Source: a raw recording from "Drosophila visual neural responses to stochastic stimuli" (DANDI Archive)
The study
The authors image neurons of the motion-detection circuit in the optic lobe of living fruit flies during visual stimulation. They alter ion channel expression in single cell types to ask how the timing of inputs to the direction-selective T4 and T5 cells sets speed tuning. Mi4 is an inhibitory medulla input to T4.

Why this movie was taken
It is one of many recordings, from control and manipulated flies, made to measure the response dynamics of single cell types. This female expresses RNAi against the calcium channel cacophony in Mi4 (Mi4_GC6f_cacRNAi); Mi4 carries GCaMP6f, brighter when calcium rises. One two-photon fluorescence panel (930 nm excitation), grey scale, fixed contrast, enlarged 2x, slightly smoothed. The clip is an excerpt of about 60 s from mid-recording (raw frames 5793-6572 of 11577); 4 raw frames are averaged per frame, about 0.31 s apart if the stated 13 Hz is right (the series header says 3 Hz), so fast changes are blurred. Stored frames appear already motion-corrected; black margins or jumps may remain, and bleaching is uncorrected. Stripes or uniform flicker are probably stray stimulus light. The stimulus during the clip, the scale and the orientation are not recorded. The clip was not chosen for its content and may be uneventful.

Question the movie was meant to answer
Does the calcium signal of Mi4 neurons with cacophony RNAi change over time during the session, and if so where, when and how fast?

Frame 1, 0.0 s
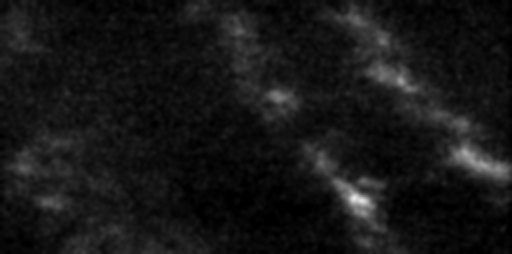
Mi4 neurons repeat once per visual column in the medulla (PMC5435463), so their arbors line up into layers that map visual space. Here GCaMP6f marks two roughly parallel, patchy bands with a dark gap between them, and weak diffuse patches on the far side. A control fly of this dataset, in which the cells stand out more clearly, shows the same plan: two narrow bands joined by thin neurites, some of which run on toward broad tufts farther away. The two bands here are therefore probably two neighbouring Mi4 strata, perhaps both in the inner medulla, and the far-side patches may be the cells' outer arbors, partly out of plane. Exact layers cannot be settled without the orientation.

From other work, Mi4 responds to light with sustained calcium (PMC5737883) and is GABAergic, contacting the base of the T4 dendrite in layer M10 (PMC5435463, PMC6338461). This probably delayed inhibition is thought to help T4 reject motion in the wrong direction. Cacophony is the calcium channel that drives evoked transmitter release in Drosophila (PMC9352347). Its knockdown should reduce calcium entry at Mi4 terminals and may reshape response timing, which the recording tests.

At this moment GCaMP6f is visible in both bands, strongest in a few clusters, each perhaps one or a few columns' arbors. One frame cannot separate resting calcium from a visual response, and uneven brightness may equally reflect reporter level, arbor density or focal depth.

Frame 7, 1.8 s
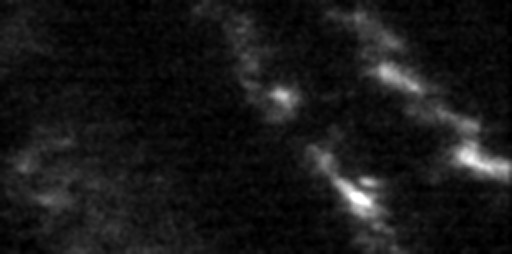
Mi4 calcium probably rises in both bands, most consistently in the columns of the brightest core and of the cluster at the end of the other band. After a dip at about 0.6 s these climb over roughly a second and are about half brighter at 1.8 s than at the start. Several other clusters rise too, but the far end of the brighter-ended band is no brighter than at 0.0 s, so the change is not uniform.

Faint horizontal stripes appear at about 0.9 to 1.5 s, together with the rise. They probably come from stimulus light, so a change in the visual stimulus may have depolarized many columns at once, with the signal spreading through each Mi4 cell to both arbors. One coincidence does not prove this. Stray light itself does not explain the unequal gains, but the far-side patches also brighten around 1 s and the clusters change shape, so a shift in focus probably contributes.

If the rise is calcium, it still enters despite the knockdown, perhaps through residual Cacophony, other voltage-gated channels or calcium-permeable receptors. GCaMP6f and averaging slow the apparent climb.

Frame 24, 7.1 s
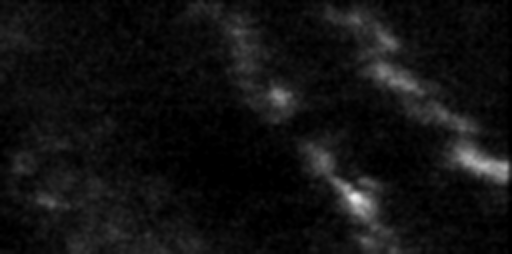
Mi4 calcium in the columns of the core and the end cluster probably stays raised, with interruptions, for about four seconds and then falls. Both clusters dip by about a quarter near 2.5 to 2.8 s, recover, and are as bright at 5.8 s as at 1.8 s. By 7.1 s they have lost about a third of that brightness. The stripes stay until about 6 s and fade just before this fall, so the columns may have followed one sustained stimulus, with pumps and buffers clearing calcium when it stopped. That would suit Mi4's sustained responses in other work, but one such episode is weak evidence.

The swings within the episode are almost as large as the fall. Small focal shifts probably cause many of them, since they involve clusters in both bands within a fraction of a second. Focus probably also contributes at 7.1 s, when the arbors look softer and the small process beside the brightest cluster loses its sharp outline.

The same clusters stay brightest throughout, so that ranking probably reflects stable reporter level, arbor density or resting calcium. No effect of cacophony knockdown on timing can be read from this interval.

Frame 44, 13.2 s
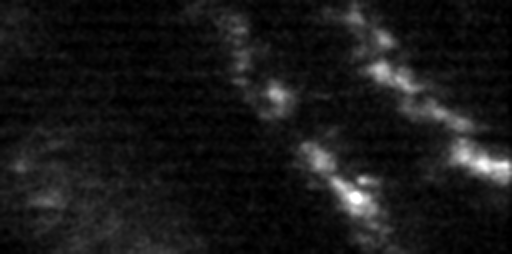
Mi4 calcium probably stays low in the columns of the end cluster while the stripes are absent, and rises again when they return. The end cluster remains dim from 7.4 to about 12 s, apart from one brief peak near 8 s. The stripes start to strengthen at about 11 s and are clear by 12.6 s; between 12.0 and 13.2 s the end cluster gains about half and the core about two fifths. A common depolarization of these columns by the stimulus could produce this step, as at 1 to 2 s.

The arbors farther along both bands behave differently. They recover at 9 to 10 s without stripes, while the end cluster stays dim, and dim again by 11 to 12 s. The core recovers with them. Columns viewing different stimulus regions, or tissue tilt, could explain this.

Focus remains an alternative for part of the late step. From 11.1 s the small process beside the core becomes a compact spot, and by 13.2 s the arbors resolve into finer puncta, probably varicosities. The far-side patches brighten somewhat too, though less than the end cluster.

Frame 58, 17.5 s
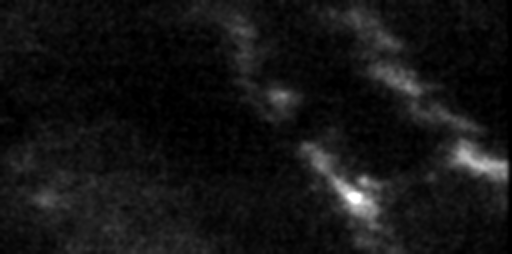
Mi4 calcium in the columns of the core and the end cluster probably stays raised for about four seconds, with one interruption. Both are near their highest from 13.5 to 14.2 s, dip at 14.8 s, recover by 15.4 s and are bright again at 16.9 s. The stripes last until about 16.3 s. By 17.5 s the end cluster has lost about a fifth of its 16.9 s brightness, while the core is still well above its level before the episode. A sustained depolarization in step with the stimulus, with calcium outlasting it by about a second, would fit, as in the episode that began near 1 s.

Tissue movement shapes the faster swings. The dip at 14.8 s occurs while the stripes are strong and also affects the clusters farther along both bands. Varicosities resolve at 13.2 and 16.9 s and merge into smooth streaks at 17.5 s, and the shifting dark margin shows that the brain is moving. The far clusters are dimmest at 17.5 s, so defocus probably adds to the loss there.

No knockdown-related kinetics can be read here.

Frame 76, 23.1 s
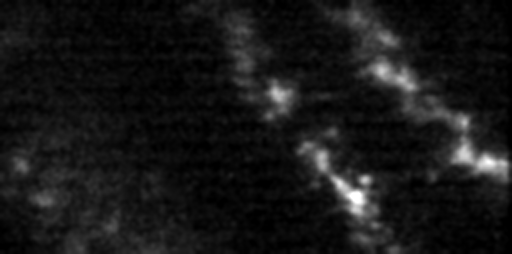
Mi4 calcium probably falls in the columns of the core and the end cluster by 18.5 s, stays low for about three seconds, and rises again between about 21.8 and 23.1 s. The stripes are absent during the low period and return at about 21.5 to 22.8 s. This is the third time these clusters brighten as stripes appear, about 10 s after the last, so a repeating visual stimulus probably drives them.

The rise survives a comparison of similar planes. At 19.4 and 23.1 s the arbors resolve into nearly the same varicosities, with the same compact process beside the core, yet the core and end cluster are about 30% brighter at 23.1 s and the isolated cluster in the core's band about a fifth brighter. The far end of the other band and the far-side patches barely differ, so a uniform gain in light is unlikely.

Movement still explains much of the shared dimming at 18.5 and 20.3 s. The far ends of the bands are brightest at 19.7 to 20 s, when the core and end cluster are dim, so not all columns respond to the stimulus alike. Whether cacophony knockdown slows or weakens the rise cannot be judged without controls.

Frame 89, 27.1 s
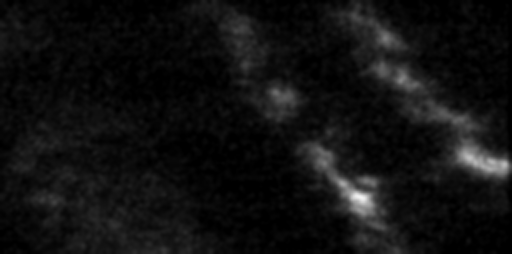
Mi4 calcium probably stays raised in the columns of the core and the end cluster until about 26.8 s, then falls quickly. Both peak at 24.6 s, dip modestly to about 25.2 to 25.5 s, and are high again at 26.5 to 26.8 s. By 27.1 s the core has lost about a fifth and the end cluster nearly a third. The stripes weaken after 25.8 s and are gone by 27.1 s, so the raised period again lasts about as long as the stripes and ends shortly after them. The stimulus probably holds these columns depolarized, and pumps clear calcium when it ends.

The isolated cluster and the other clusters farther along both bands follow a different course. They share the bright period at 23.4 to 24.6 s, when the signal stays high although the plane changes, but most have dimmed by 25.8 s, while the stripes are still strong. Columns may differ in their view of the stimulus, or the tissue may have tilted.

The far-side patches fade at 27.1 s along with the arbors, so focus probably exaggerates the last step. A decay time for the knockdown cannot be read from this.

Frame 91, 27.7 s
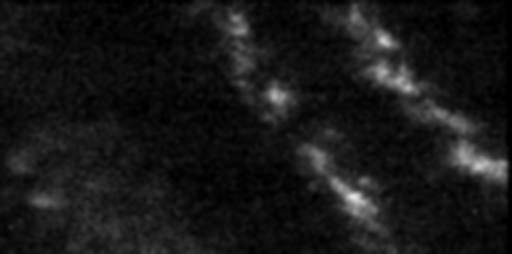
Mi4 arbors brighten abruptly at 27.7 s, but a shift of the tissue plane probably explains most of this, with no clear evidence for a new calcium rise. Most arbors are still faint and smooth at 27.4 s. Within about 0.3 s, those farther along both bands resolve into brighter puncta, probably varicosities. The brightest core and the end cluster of the other band gain much less and are no brighter than at 27.1 s. The small process beside the core has also changed from a flattened streak to a compact spot, and a far-side patch condenses into a distinct spot.

A common depolarization could brighten many columns, but would not by itself reshape arbors in this way. The dark gap is also slightly lighter, so a little stray light may add to the signal.

The quick recovery suggests that the dimming of the farther clusters at 27.1 to 27.4 s was largely loss of focus. The core and end cluster do not regain their 26.8 s level when the plane returns, and the stripes remain absent, so their fall is more likely to be calcium.

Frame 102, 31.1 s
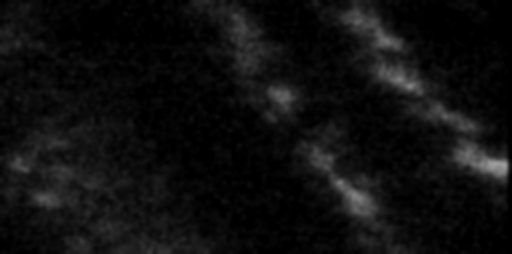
Mi4 calcium probably stays low in the columns of the core and the end cluster, and no stripes are present during these three seconds. Both clusters lie well below their level at 26.8 s and drift down slightly further. The compact process beside the core marks roughly similar planes at 27.7, 28.9, 29.5 and 30.5 s; between the first and last of these the core and end cluster lose nearly a fifth. Weaker depolarization, with pumps clearing calcium, would fit.

The loss is local. The isolated cluster changes little over the same planes, and the far end of the other band is at least as bright at 29.5 and 30.5 s as at 27.7 s. General bleaching or a fading light source would not spare them, although tilt could.

The last drop, from 30.5 to 31.1 s, is different because the core, the farther clusters and the far-side patches all dim by roughly a quarter to a third. The compact process disappears, varicosities blur and the dark gap darkens, so a shift of plane and less light explain this step better than calcium. No knockdown-specific decay time can be read here.

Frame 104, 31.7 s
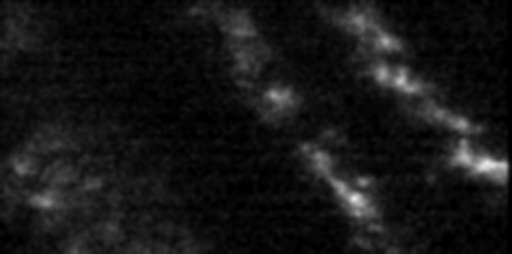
Mi4 arbors regain their fine structure and brightness in both bands within about 0.6 s, and return of the tissue to a nearby plane probably explains most of this. By 31.4 s the compact process beside the brightest core reappears, and the smooth streaks of the other band break into puncta, probably varicosities. The farther clusters return to about their 30.5 s level or slightly above it, and the far-side patches sharpen and brighten as well.

A calcium rise may be added between 31.4 and 31.7 s. The compact process is present at both moments, yet the core and the end cluster brighten further, as renewed depolarization could produce, and the end cluster already exceeds its 30.5 s level. Faint stripes return over the same moments, about 10 s after their previous start, as they did at the earlier rises of these clusters. However, the planes are not identical: part of the core's band becomes smoother while the end cluster gains a distinct branch.

The quick recovery supports loss of focus as the main cause of the 30.5 to 31.1 s drop. It gives no measure of knockdown-dependent kinetics.

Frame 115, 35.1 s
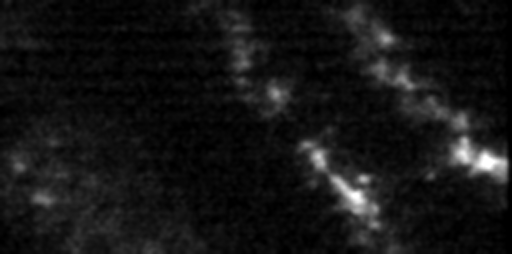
Mi4 calcium probably rises in some columns while falling back in others. After a brief brightening of almost all arbors at 32.0 s, which includes the far-side patches and is probably a focal shift, the core and the end cluster climb again and stay high from about 33.2 s. At 35.1 s the end cluster is about 30% and the core about a third brighter than at 31.7 s, while the isolated cluster and the far ends of both bands are a quarter dimmer.

Stripes are present throughout, strongly from 32.0 s, so this is the fourth time that these two clusters rise and hold during stripes. At 33.8 and 35.1 s the arbors resolve into similar varicosities, with the compact process present, yet the end cluster and the nearby arm of the core's segment are brighter at 35.1 s and the isolated cluster is dimmer. Neighbouring columns viewing different parts of the stimulus could produce this split.

The two gaining clusters might even belong partly to the same columns; the tiny spot in the gap between them may be a linking neurite, but no path can be traced. Tilt is the main alternative, because the far-side patches also fade. The effect of cacophony knockdown on timing remains unreadable.

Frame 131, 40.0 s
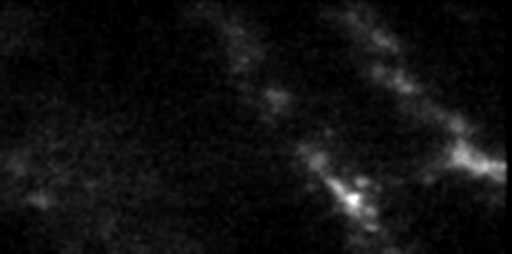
Mi4 calcium probably falls in the columns of the end cluster and the core when the stripes stop, ending the rise of 32 to 36 s. Both stay bright until 36.3 to 36.6 s and dim within about 0.6 s, as the stripes disappear at 36.9 s. By 37.5 s the varicosities and compact process again resolve much as at 35.1 s, yet the end cluster is about a quarter weaker, while clusters farther along both bands are little changed or brighter. Weaker depolarization, with pumps clearing calcium, fits this local loss, though tilt remains possible.

The low state is not steady. The core and end cluster dip again at 38.5 s, then brighten together to a peak at 39.4 s without stripes, and lose about a quarter to a third of it by 40.0 s. At the peak the arbors are smooth and the surrounding background is lighter, so movement or added light probably contributes, and a spontaneous or differently driven calcium rise is unproven.

A faint strand at 36.0 and 40.0 s runs through the spot in the gap toward the core's small process. This strengthens my guess of a linking neurite, though continuity within one Mi4 cell is unproven. Focus changes prevent assigning the speed of the fall to the knockdown.

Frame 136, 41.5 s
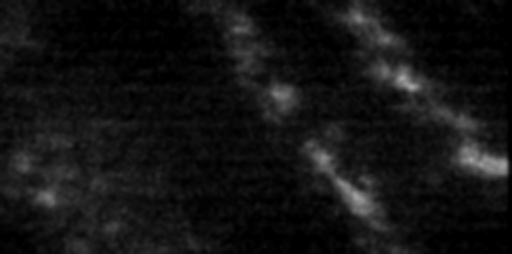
Mi4 calcium probably falls in the columns of the brightest core, while arbors higher in both bands hold steady and then brighten. Most of the core's loss comes between 40.0 and 40.6 s. It is still strong at 40.3 s, when already smooth, but clearly weaker at 40.6 and 41.2 s, when the small process beside it is again compact, so blur alone is a poor explanation. The end cluster of the other band also weakens to about 40.9 s and recovers slightly. Reduced depolarization in these columns, with pumps clearing calcium, could produce this.

Tilt of the tissue remains a serious alternative: the upper clusters and far-side patches brighten by 41.5 s as the core smooths, and faint stripes return, so stray light may add a little. The upper gain is therefore weak evidence for calcium entry.

The spot and strand in the gap fade and are not clear at 41.5 s, leaving the linking neurite unconfirmed. The fast drop cannot be read as knockdown-dependent decay.

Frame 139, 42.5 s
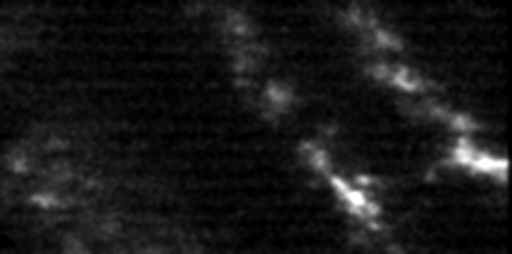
Mi4 calcium probably rises in the columns of the brightest core and of the other band's end cluster, reversing the falls of the previous interval. Both climb step by step and nearly double in brightness over about a second. Refocusing explains part of the start, since the compact process beside the core re-forms by 41.8 s, when the farther clusters brighten too. It then stays compact while the core and end cluster brighten further and most arbors farther along both bands level off or dim, so blur or stray light alone is a poor explanation.

The stripes return from about 41.5 s and are strong by 42.5 s. This is the fifth rise of these two clusters with returning stripes, each about 10 s after the last. A stimulus that alternates roughly every five seconds therefore probably drives Mi4 in these columns, more than in the others. Tilt alone would have to repeat on the same schedule.

The spot in the gap returns, and by 42.5 s a curved strand joins it to the end cluster, with a fainter trace toward the core's small process. This strengthens the linking-neurite idea and may explain why these clusters change together, though continuity within one Mi4 cell remains unproven. Both clusters approach the display limit, so the rise's full size cannot be judged.

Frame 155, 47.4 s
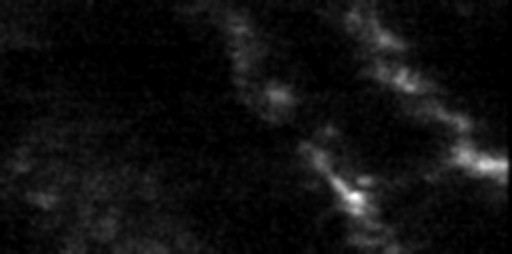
Mi4 calcium in the columns of the brightest core and of the other band's end cluster probably stays raised for about four more seconds and then falls abruptly. Both peak at 43.1 s, settle to a lower but still high level with small swings, and are strong at 46.5 to 46.8 s. Within about 0.6 s they then lose about a quarter to a third of their brightness. The stripes disappear at 46.8 s, just before the fall, as at the end of the earlier episodes. Sustained depolarization during one phase of the stimulus, with pumps clearing calcium afterwards, would fit.

The isolated cluster in the core's band instead peaks around 45 s before fading, so columns may differ in timing, or the tissue may have tilted. At 47.4 s the farther clusters, the far-side patches and the gap also darken, so defocus or less stray light probably exaggerates the final drop.

The spot in the gap persists through several planes, and a thin strand again joins it to the end cluster at 46.5 s. This supports a real neurite, but its link to the core remains unproven. The knockdown's share in the timing cannot be read without controls.

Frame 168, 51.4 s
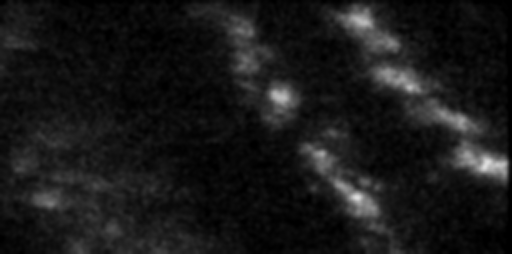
Mi4 calcium probably stays low in the columns of the core and the end cluster for most of this interval, while no stripes are present. Both remain well below their level at 42 to 46 s, apart from a brief peak near 49 s. That peak coincides with a lighter gap and brighter far-side patches, so a change of plane or light probably adds to it. All arbors reach a low point at 50.2 s and recover by 50.8 s as their varicosities sharpen, so that step is largely refocusing.

The clusters farther along both bands then jump at 51.4 s. They are brighter although smoother, which loss of sharpness would not produce, and renewed depolarization of these columns is possible. However, within the last 0.3 s the far-side patches gain by a similar fraction, with streaks in the tissue, so a shift of the imaged plane is at least as likely. The core barely changes and the end cluster gains less.

The core's small process splits into two faint spots by 51.4 s, which also suggests a different plane. No knockdown-dependent speed can be read.

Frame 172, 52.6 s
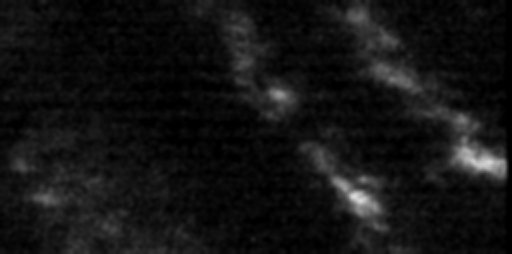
Mi4 arbors farther along both bands lose the brightness they gained at 51.4 s, and whether calcium falls there is uncertain. The isolated cluster and its counterparts in the other band dim by 51.7 s. At 52.0 s the arbors resolve into sharp puncta, probably varicosities, yet these clusters stay weaker than in the smoother view at 51.4 s, so blur alone is a poor explanation. Reduced depolarization could produce this, but the jump lasted only about 0.3 s at its peak and appeared in the far-side tissue too, so a passing change of plane is at least as likely.

The core and end cluster go the other way. Both dip at 51.7 s, when the background also darkens, then climb and end slightly brighter than at 51.4 s. The stripes return by 52.6 s, about 10 s after their previous start. As stray light they cannot explain opposite changes, but as a marker of the stimulus they fit a new depolarization beginning in the columns of these two clusters.

Tilt still contributes, because the small process beside the core changes from compact to a streak and the middle of the other band thins out. No knockdown-dependent time can be read.

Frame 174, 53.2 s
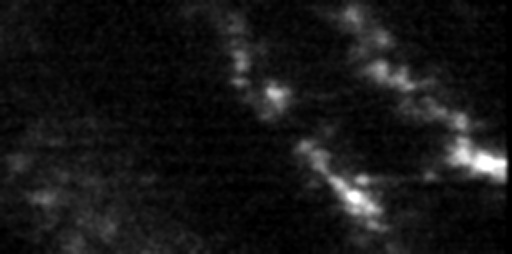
Mi4 calcium probably rises in the columns of the end cluster and the core, the sixth such rise as stripes return, while refocusing explains much of the wider brightening. The end cluster already gains slightly by 52.9 s, when its arbors are still smooth and the farther clusters and core have not clearly gained, so sharper focus does not easily account for that first step. By 53.2 s it is over two fifths brighter than at 52.6 s, and the core over a third. Local depolarization by the stimulus would fit, although tilt could add to it.

Within the last 0.3 s the arbors of both bands resolve into puncta, probably varicosities, and the small process beside the core becomes compact again, as expected if the tissue returns to a nearby plane. The end cluster reaches the display limit, hiding its full size. The far-side patches do not brighten, so added stray light is a poor explanation.

The spot in the gap returns with a faint line to the core's process. This fits a linking neurite, but the line runs parallel to the stripes and could be one of them. No knockdown-dependent rise time can be read.

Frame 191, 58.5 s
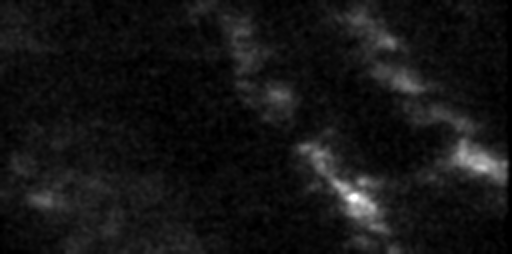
Mi4 calcium in the columns of the end cluster and the core probably stays raised for about four seconds, then falls, most clearly in the end cluster. That cluster settles below its 53.2 s peak but remains bright, with modest swings, until about 57.5 s. The stripes vanish at 56.9 s, and by 58.5 s the end cluster has lost about a fifth of its 57.5 s brightness. The core falls more slowly and is still strong at 58.2 s. Depolarization held during one phase of the stimulus, with pumps clearing calcium over the next one to two seconds, would fit the earlier episodes.

The arm of the core's segment brightens to its highest level at 57.2 to 57.5 s, just after the stripes end, so columns may differ in timing, but tilt could also cause this. The loss of puncta by 54.2 s is probably defocus. At 58.5 s the farther clusters of both bands also dim while the nearest far-side patch persists, which argues against a uniform loss of light.

The gap spot is distinct at 57.5 s, after the stripes have gone. Across the stripe-free moments so far, a thin line consistently runs from the core's small process through this spot to the end cluster, so a linking neurite is now likely, though whether it belongs to one Mi4 cell is unproven.

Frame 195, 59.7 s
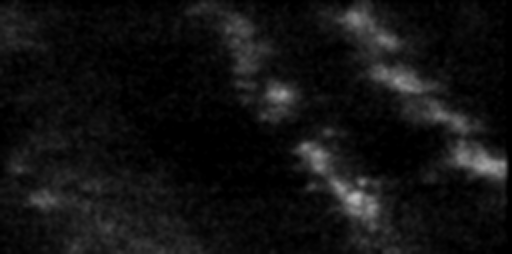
Mi4 calcium probably continues to fall in the columns of the core and the end cluster, with no stripes present, as after the earlier episodes. Between 58.5 and 59.7 s both lose about a quarter of their brightness. The core drops in two steps, at 58.8 s and again at the end, with a partial recovery between. It was brighter in the blurred view at 58.8 s than at 59.7 s, so softness alone does not account for the loss. Reduced depolarization, with pumps clearing calcium, would fit.

The farther clusters do the opposite. They dim and blur at 58.8 s, brighten by 59.1 s and resolve into sharp varicosities at 59.4 s, along with the compact process beside the core, so much of that recovery is refocusing. Yet at 59.7 s, when they are smooth again, the isolated cluster and the other band's far clusters stay brighter than at 58.5 s, and the background is no lighter. A modest calcium rise there is possible, but tissue tilt would also produce opposite changes along the bands.

This last interval adds no usable knockdown-dependent kinetics.

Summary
Mi4 neurons repeat once per visual column and, from other work, respond to light with sustained calcium (PMC5737883) and release GABA at the base of T4 dendrites (PMC5435463), an inhibition that helps T4 compute motion direction. Here GCaMP6f marks two patchy bands, probably neighbouring Mi4 strata, with weak far-side patches that may be outer arbors.

Despite cacophony RNAi, Mi4 in one group of columns probably follows a repeating visual stimulus. The brightest core and the end cluster of the other band rise six times, near 1, 12, 22, 32, 42 and 52 s, each time as the faint stripes of stray stimulus light return. They stay raised for about five seconds and fall back as the stripes stop, over a cycle of about 10 s. The isolated cluster follows weakly, and clusters at the far end of both bands do not follow. Tissue movement reshapes the arbors throughout and probably causes most of the faster swings, including the 27.7 s jump, the 30.5 to 31.7 s drop and recovery, and the 51.4 s jump.

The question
Yes. The signal of knockdown Mi4 changes repeatedly, mainly in the columns of the core and end cluster. During stripes the end cluster is about 40 to 50% brighter than in the neighbouring stripe-free periods in every cycle, and the core about 15 to 50%. In frames with closely matching planes the gain is still about a third for both, while the far end of the bands does not change, so focus or stray light alone cannot explain it. Averaged over cycles, most of the rise takes about a second and is complete in about two. Half of the fall usually takes 0.5 to 2 s, with a slower remainder until the next cycle. Averaging, indicator kinetics and the uncertain frame rate limit these values. There is no steady drift: the last two cycles are within about 10% of the first two. One exception is a core and end cluster peak at 39.4 s without stripes.

What the stripe phase shows the fly, including whether it is brighter, is unknown. In another knockdown fly with similar stripes most arbors dim during them and a few brighten. The control clips opened have no clear stripe cycle to align to, so no effect of the knockdown on size or timing can be judged.

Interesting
1. The responding clusters lie at the same end of both bands, and one part of the far-side tissue also brightens weakly with the stripes, while another part and the far ends of the bands tend slightly the other way. These may be columns that see different parts of the stimulus, or an opposing surround. The locking to stripes is fairly certain, the cause is not. Mapping each cluster's receptive field with logged stimulus times would test it.

2. A thin neurite runs from the core's small process through the spot in the gap to the end cluster; it stands out when stripe-free frames are averaged, so it is probably real. It may carry one Mi4 cell's signal between strata, which would help explain why these clusters change together. A high-resolution stack, or single-cell labelling matched to the connectome, could trace it.

3. The same clusters usually stay brightest. This could reflect unequal reporter level, arbor density, resting calcium or knockdown strength between columns. A co-expressed red marker would separate reporter level and density from calcium, and would also remove movement; tagged endogenous Cacophony, labelled in Mi4 only, could show whether knockdown varies between cells.

